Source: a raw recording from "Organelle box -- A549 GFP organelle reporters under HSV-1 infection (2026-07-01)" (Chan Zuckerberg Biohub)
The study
Live A549 human lung adenocarcinoma cells, each well carrying one GFP-tagged organelle marker, are left uninfected or infected with mCherry-tagged herpes simplex virus 1 (HSV-1) at MOI 3 and imaged on a spinning-disk confocal.

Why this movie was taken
It is one of 16 infected fields from well B3 for this marker; 9 uninfected fields come from well A3. Fields of one well may overlap and are not independent replicates. Top left: GFP-tagged SLC3A2, a plasma membrane marker, as a maximum projection that may not span the cells' whole depth. Top right: label-free phase, one plane. Bottom left: the virus's mCherry, which fills infected cells, one plane. Bottom right: Hoechst (DNA), one plane. There are 7 frames, at 0, 3, 6, 9, 12, 15 and 18 h after virus was added; 0.351 µm per pixel. Cells can move, divide or detach unseen between frames. Contrast is fixed, with gamma 0.7, and the brightest parts can saturate. Bleaching, drift and focus are not corrected. The field was not chosen for what it shows.

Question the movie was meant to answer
Do the plasma membrane marker, cell shape, nuclei and viral mCherry signal change over 18 h after virus is added, and if so, when and in which cells?

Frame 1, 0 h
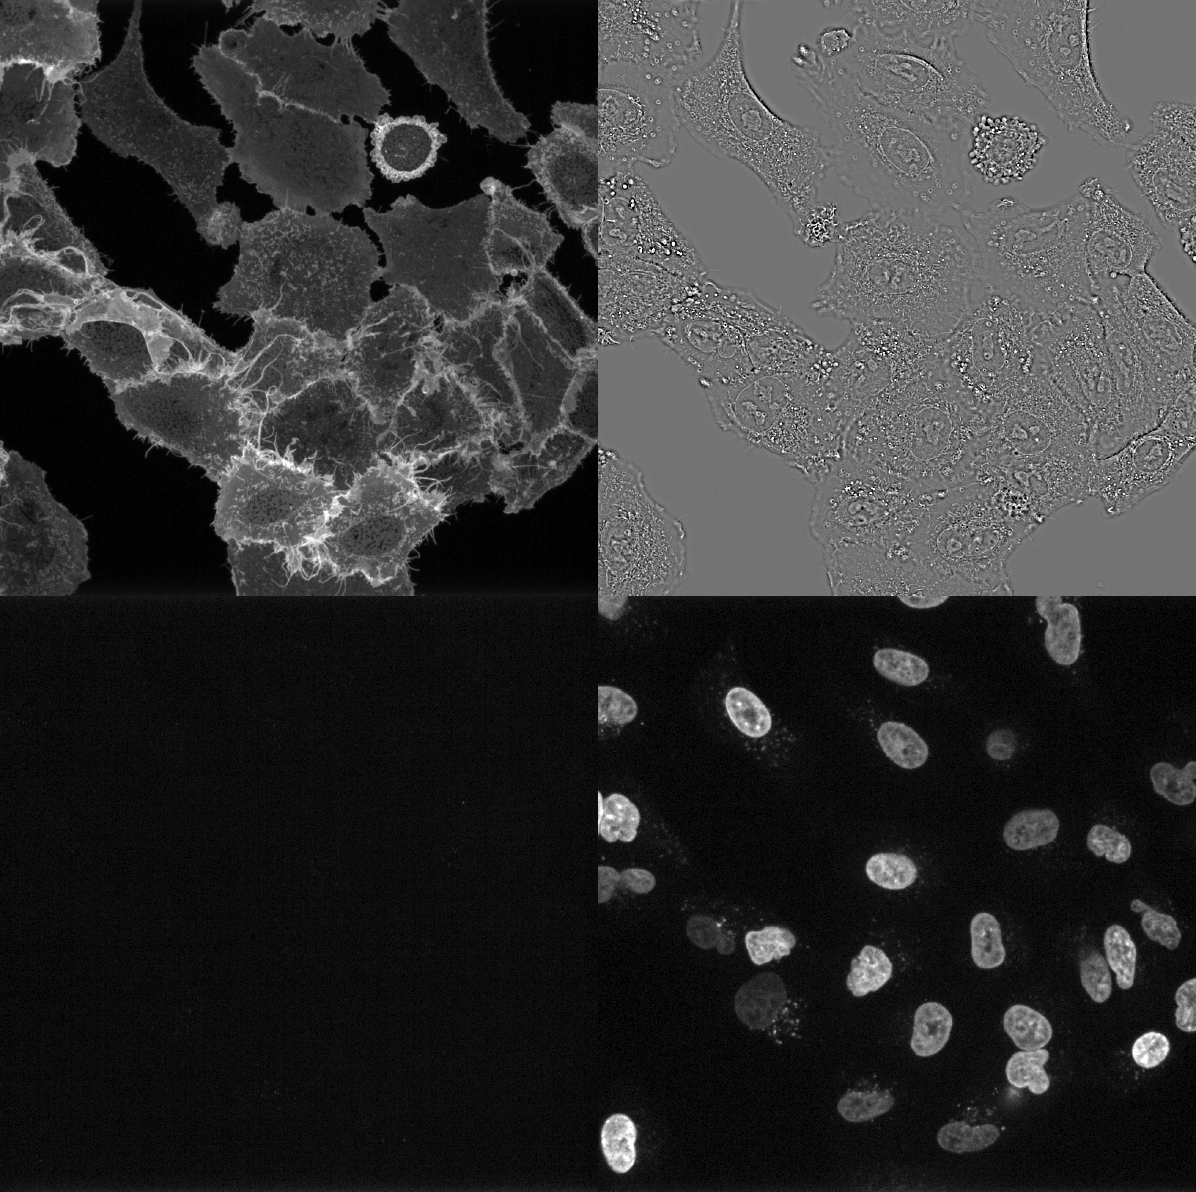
These A549 cells are lung-derived epithelial cancer cells growing as a loose island. SLC3A2 (CD98 heavy chain) is a surface glycoprotein that escorts amino-acid transporters such as LAT1 to the plasma membrane and binds β1 integrins, so its GFP tag reports both membrane shape and where this cargo resides. From other work, HSV-1 fuses with host membranes, sends its capsid along microtubules to a nuclear pore, and transcribes and replicates its DNA in the nucleus. Later it remodels chromatin and membranes and often rounds or fuses cells. The movie asks whether and when these cells follow that course.

At 0 h the cells appear essentially uninfected: mCherry is at background everywhere, as expected before viral genes can be expressed, though this cannot show which cells have bound virus. Most cells are flat and well spread, with SLC3A2 over their surfaces and enriched in thin protrusions and folds at contacts. Their nuclei are mostly oval, some lobed, with textured chromatin and nucleoli visible in phase. One cell is already rounded, with a bright SLC3A2 rim and a small, dim nucleus without evident condensed chromosomes; it is probably poorly attached or dying, and its rounding is too early to blame on viral replication.

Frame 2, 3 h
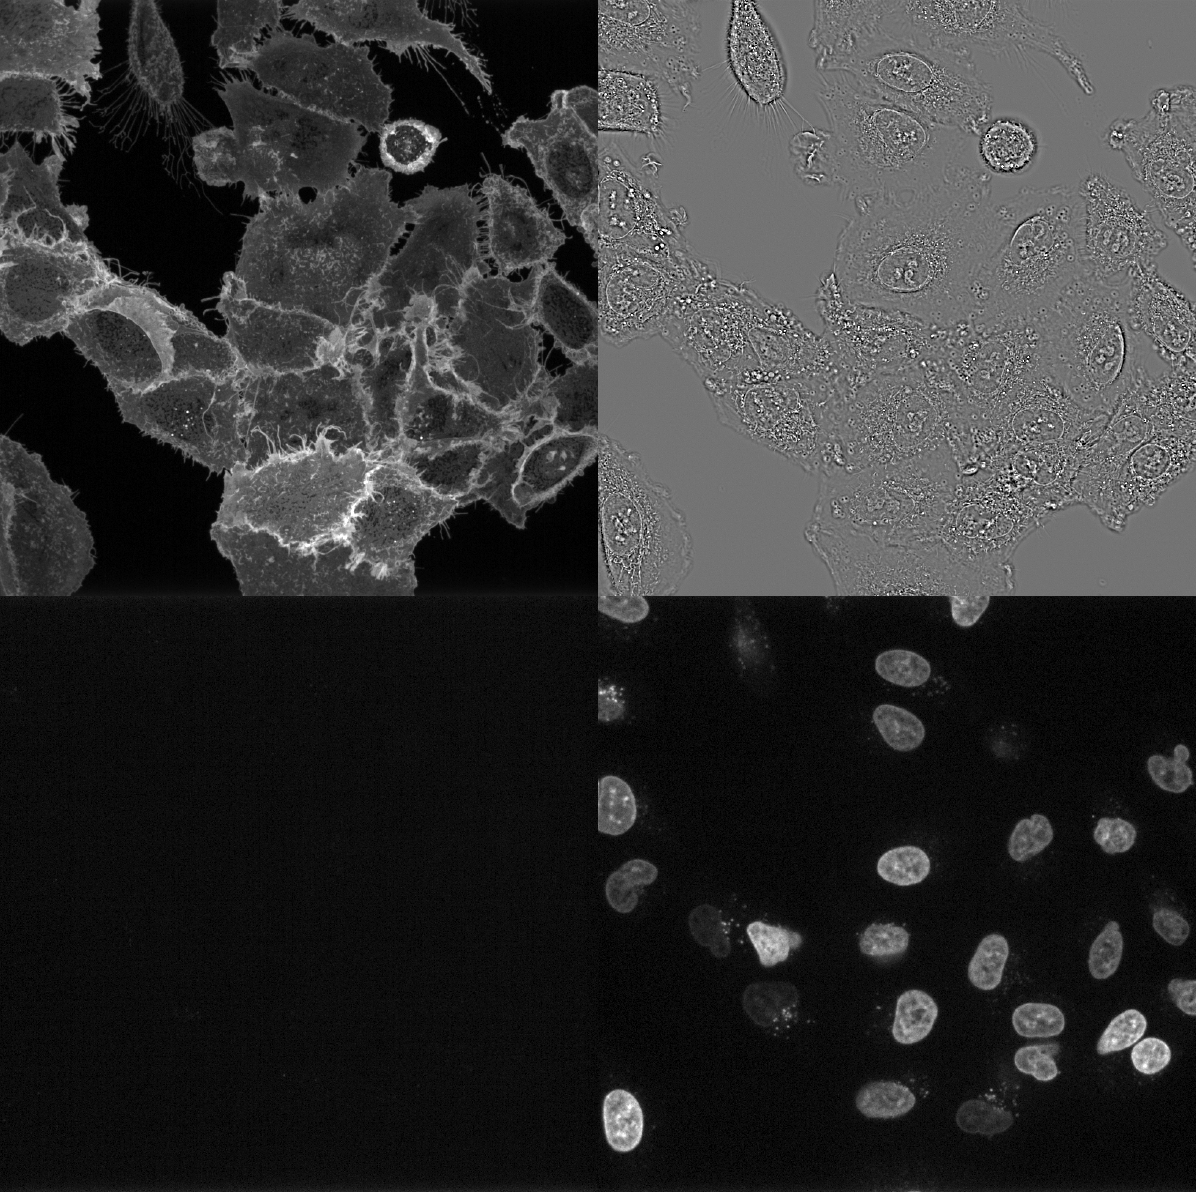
The cells show no detectable viral mCherry at 3 h, so any infection is still below reporter detection. In other work, HSV-1 has usually begun immediate-early and early transcription by now, but reporter protein must still accumulate and mature, so dark cells may well be infected.

The clearest change is in the isolated elongated cell at the island's edge. It has contracted from a broad, flat shape into a thick, phase-bright spindle, leaving fine SLC3A2-lined retraction fibres still attached to the substrate. Its nucleus is now blurred, probably because thickening lifted it out of the focal plane rather than because DNA was lost. Early viral effect, ordinary contraction during migration, or entry into mitosis could all explain this.

The other cells mostly remain spread, shifting position and reorganising SLC3A2-rich folds at their contacts, as motile A549 cells do. Most in-focus nuclei keep textured chromatin, without clear virus-like remodelling. The cell that was round at 0 h remains round.

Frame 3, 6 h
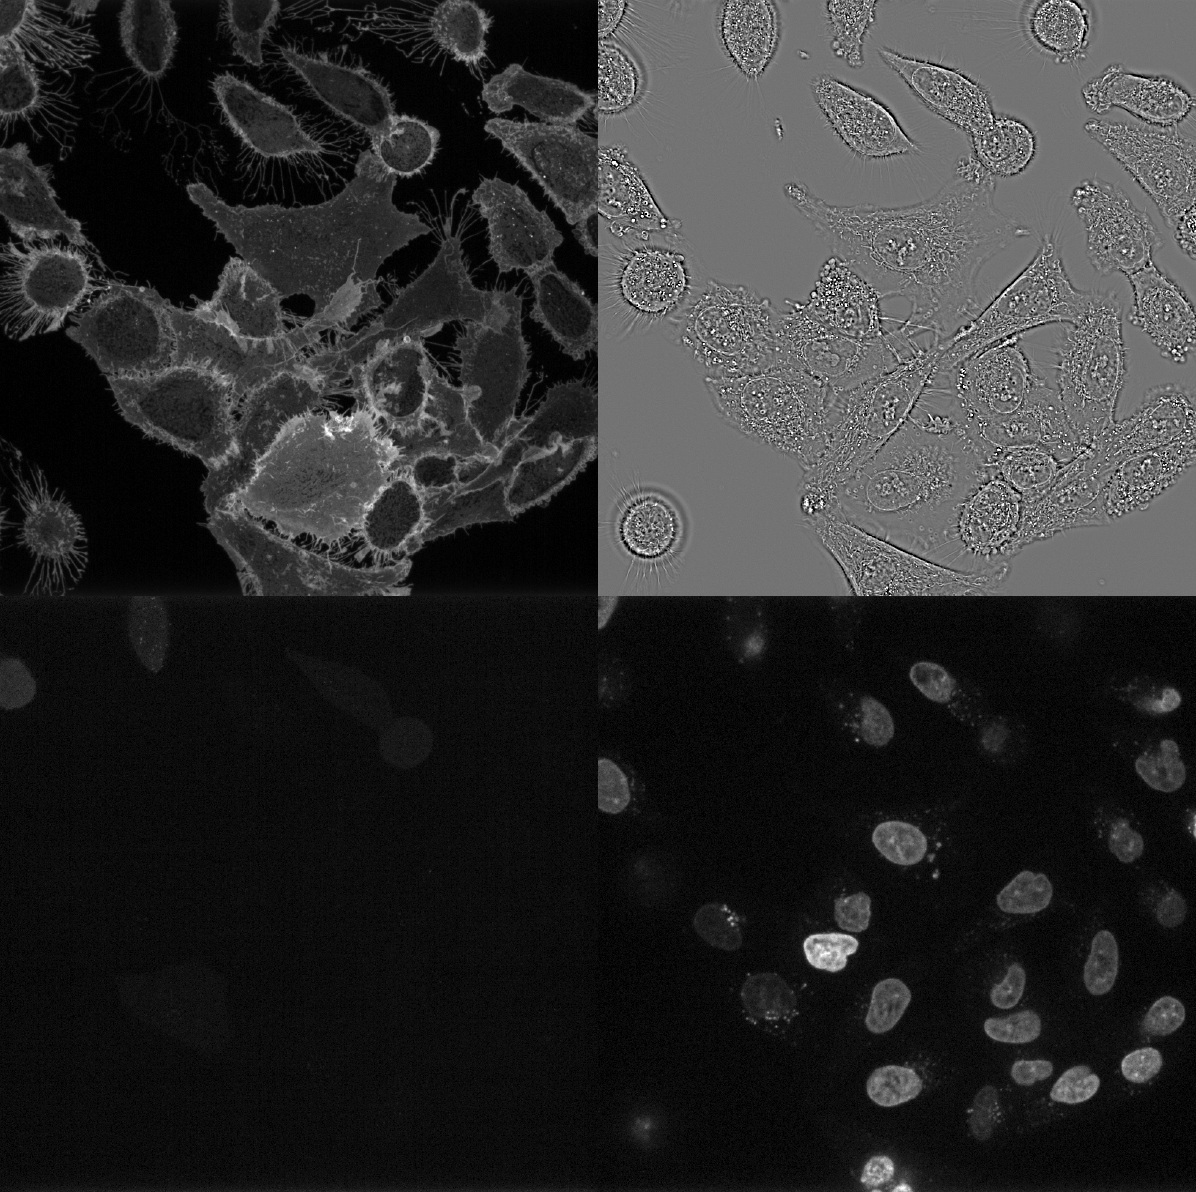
Viral gene expression has now become detectable in a minority of cells, while many cells, especially around the island, are pulling in their edges. Faint mCherry fills the spindle cell, a rounded cell at the field's edge, a touching elongated-and-round pair and one still-spread island cell. The round member appears to be the cell already round at 0 h. If so, it can still make protein, so my suggestion that it was dying looks wrong.

Several formerly flat cells are now spindles or spheres ringed by SLC3A2-lined retraction fibres, and the area covered by cells has fallen from 71 to 63% since 3 h. Uninfected fields imaged alongside kept spreading over these hours, which points to the infected well rather than imaging stress. Actomyosin contraction with weakening adhesion probably drives the withdrawal, but some rounded cells lack detectable mCherry and one positive cell remains flat, so reporter and shape are not tightly coupled. SLC3A2 signal over the cells has dropped by about 30%, even in a cell that stayed flat, so the loss is not only a matter of shape.

Most in-focus nuclei keep textured chromatin, but the nucleus of the elongated positive cell now has a Hoechst-poor patch beneath its rim, possibly an early replication compartment. The spindle's persistence, without visible condensed chromosomes, weakens the mitosis explanation.

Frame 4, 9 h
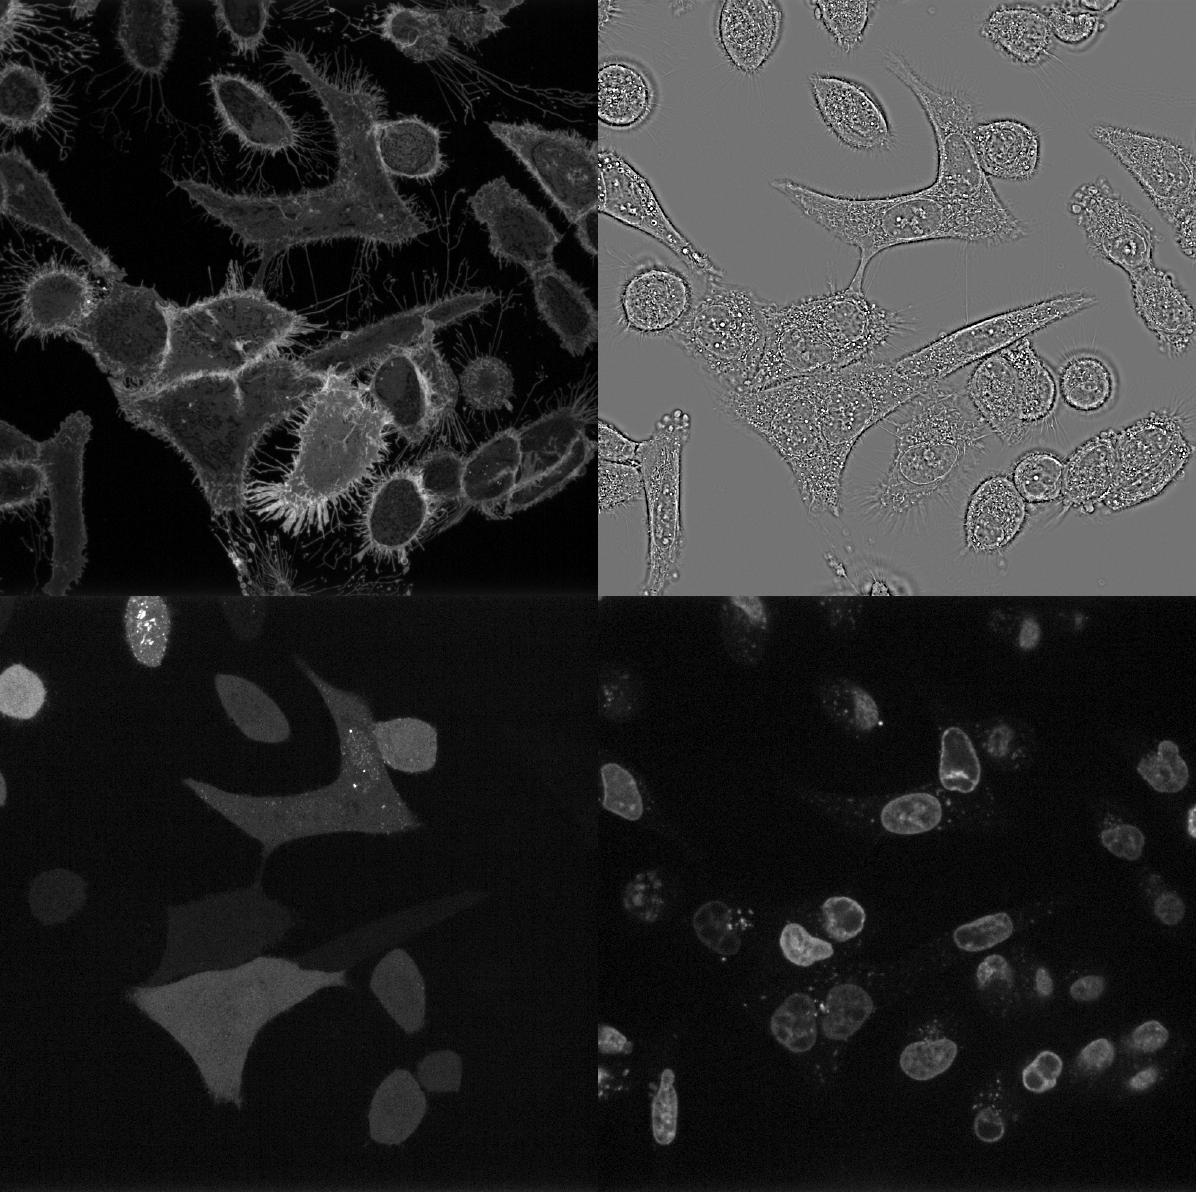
Infection has moved into abundant viral gene expression, and infected cells now appear to be fusing with neighbours. mCherry-positive cells cover about 38% of the cell area, up from 4% at 6 h, with intense puncta in the spindle; these may be assembly or vesicular sites, but the reporter alone cannot say. The positive elongated cell and its formerly dark flat neighbour now share one outline and continuous mCherry; one nucleus is Hoechst-poor inside a bright rim, the other still textured, as expected if an infected cell joined a less advanced one. The positive island cell has similarly joined the neighbour beside it: two nuclei lie together in one cytoplasm of equal mCherry on both sides, with a short SLC3A2-rich remnant between them. The dimmer cell above it also holds two nuclei in even mCherry, but a sharp mCherry step separates these two large cells. Mixed cytoplasm favours fusion over overlap, probably driven by surface gB, gH/gL and gD. The rounded partner stays separate.

Hoechst-poor interiors with bright rims are now seen in several nuclei, as expected when replication compartments push host chromatin outward. In the rounded cell beside the island, Hoechst instead lies in many scattered clumps, where a lobed nucleus was seen at 3 h; its cause is unclear.

Retraction continues, leaving SLC3A2-lined fibres even around the mCherry-dark, SLC3A2-rich cell, whose nucleus remains textured. The flat cell at the lower edge has gone, leaving membrane remnants; whether it migrated or detached is unseen.

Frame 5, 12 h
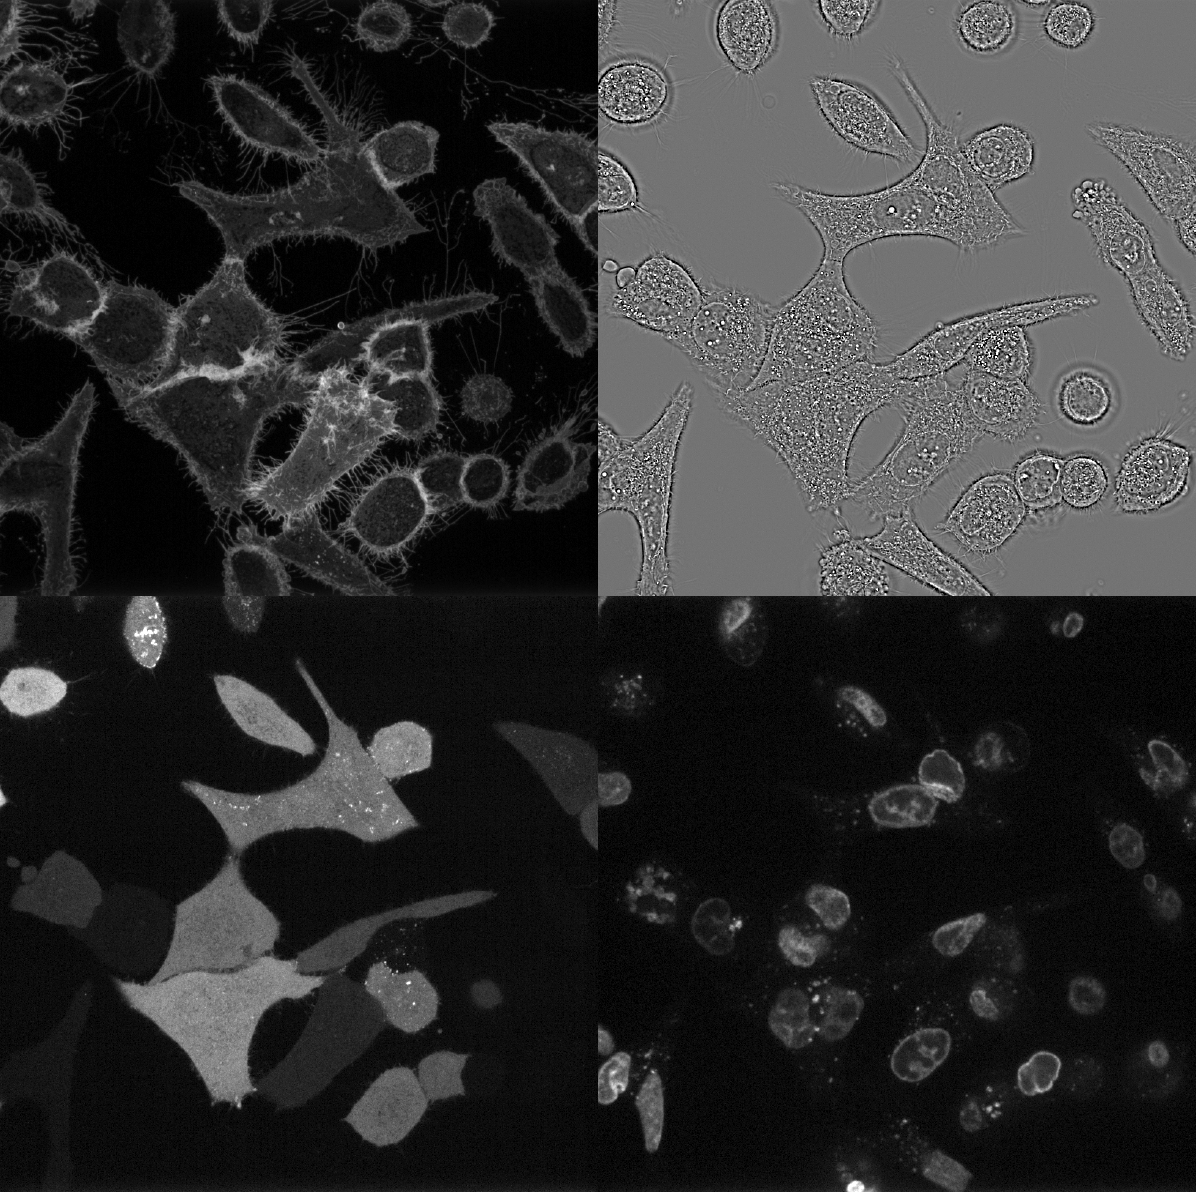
Viral protein is accumulating in most cells, while late starters are only now becoming detectable. mCherry has brightened strongly in the established positives and appears faintly in the SLC3A2-rich cell, whose nucleus has changed from textured to Hoechst-poor patches inside a bright rim, consistent with growing replication compartments.

The fused elongated pair still shares one cytoplasm, and its two nuclei have come together, as nuclei do in other syncytia, often through microtubule motors. Fusion also appears in a late starter: at the field's edge, a cell that was dark and separated from its neighbour by SLC3A2-lined membrane at 9 h now shares one outline with it, two adjacent nuclei and uniform, faint mCherry. Fusion remains selective. The two large island cells, each with two nuclei, stay apart: the upper is catching up in mCherry but still holds about 30% less, and a dark seam and thick SLC3A2-rich band lie at their contact.

mCherry puncta have multiplied in the fused pair and also lie over a dark neighbour of a positive cell. These may be virions or vesicles passing between cells, though overlap is possible.

Retraction is not one-way: the rounded cell beside the island, its DNA still in scattered clumps, has spread against its neighbour, though it now blebs. mCherry-dark cells have appeared at the lower edge, and several others remain dark.

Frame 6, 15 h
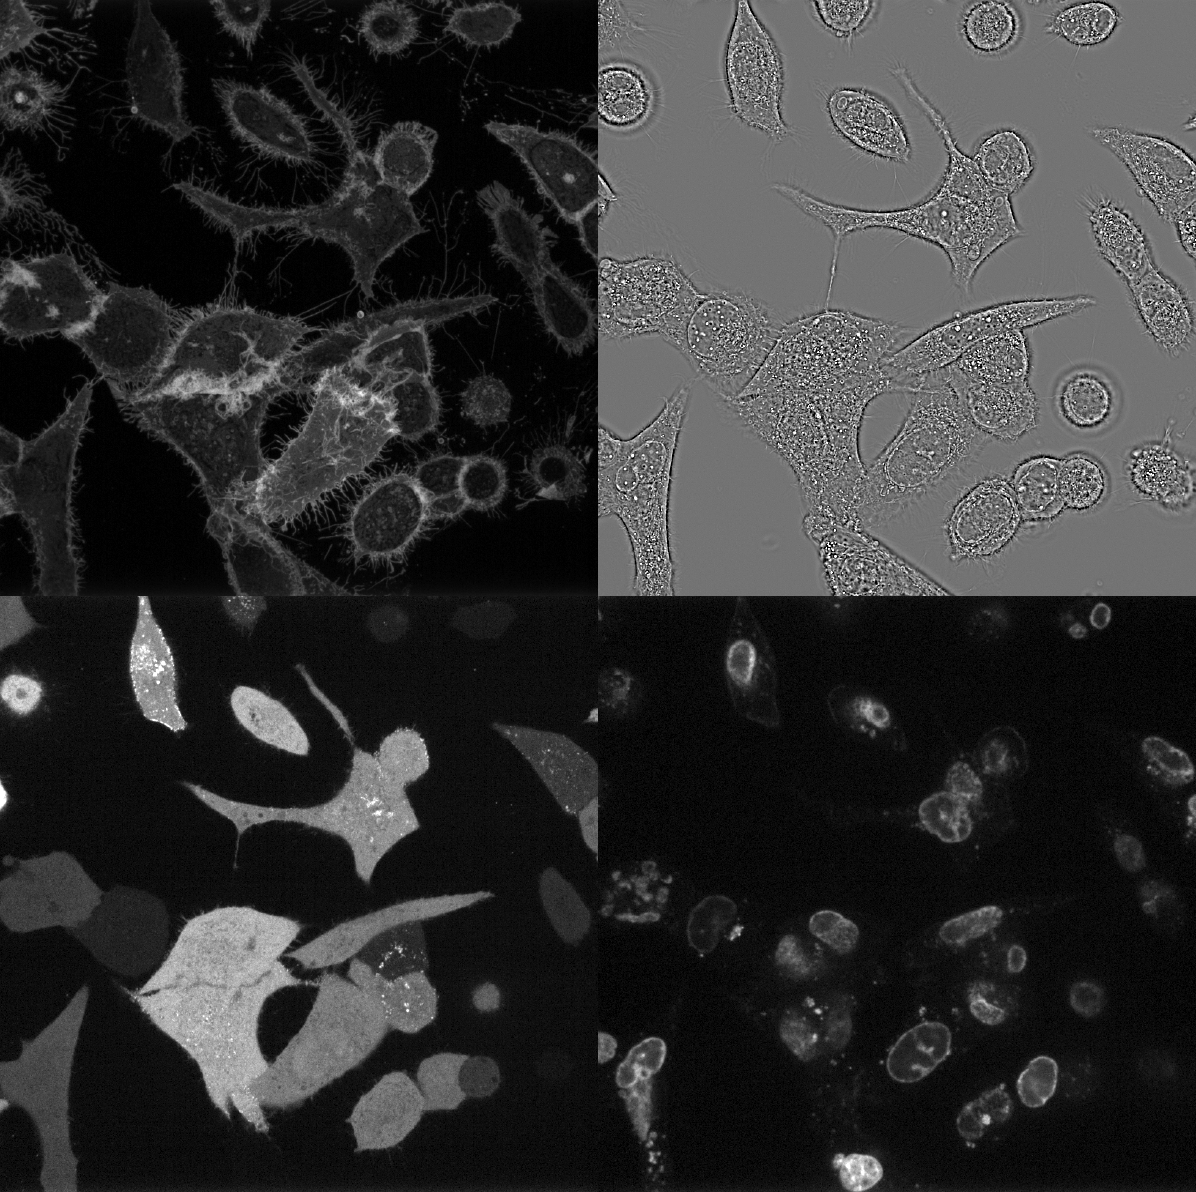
Late starters are now catching up, while cells infected earlier seem to be moving into assembly and egress. Viral mCherry has risen strongly in the SLC3A2-rich cell and has become visible in several formerly dark cells, one of them in the paired cells away from the island. The dark neighbour carrying puncta now has dim mCherry throughout its cytoplasm, with puncta in an arc near its nucleus. Local spread is possible, but so is delayed expression from the original inoculum.

In the fused elongated pair, scattered puncta have collected beside its paired nuclei. This could be a Golgi or centrosomal assembly site, but in epithelial cells HSV-1 is described as assembling at dispersed, peripheral sites (PMC11265375), so gathered vesicles are as likely. The pair has also contracted away from the island, leaving a thin tether.

The two large island cells have reached equal mCherry, but a seam and an SLC3A2-rich contact still separate them, so equal signal alone does not show that they have fused with each other.

Shape remains variable: the brightly punctate spindle has re-extended, a strongly positive oval cell has rounded, and a nearly mCherry-dark cell has become ragged, possibly dying. SLC3A2 still outlines every cell surface, but its signal over the cells is only a little over half that at 0 h.

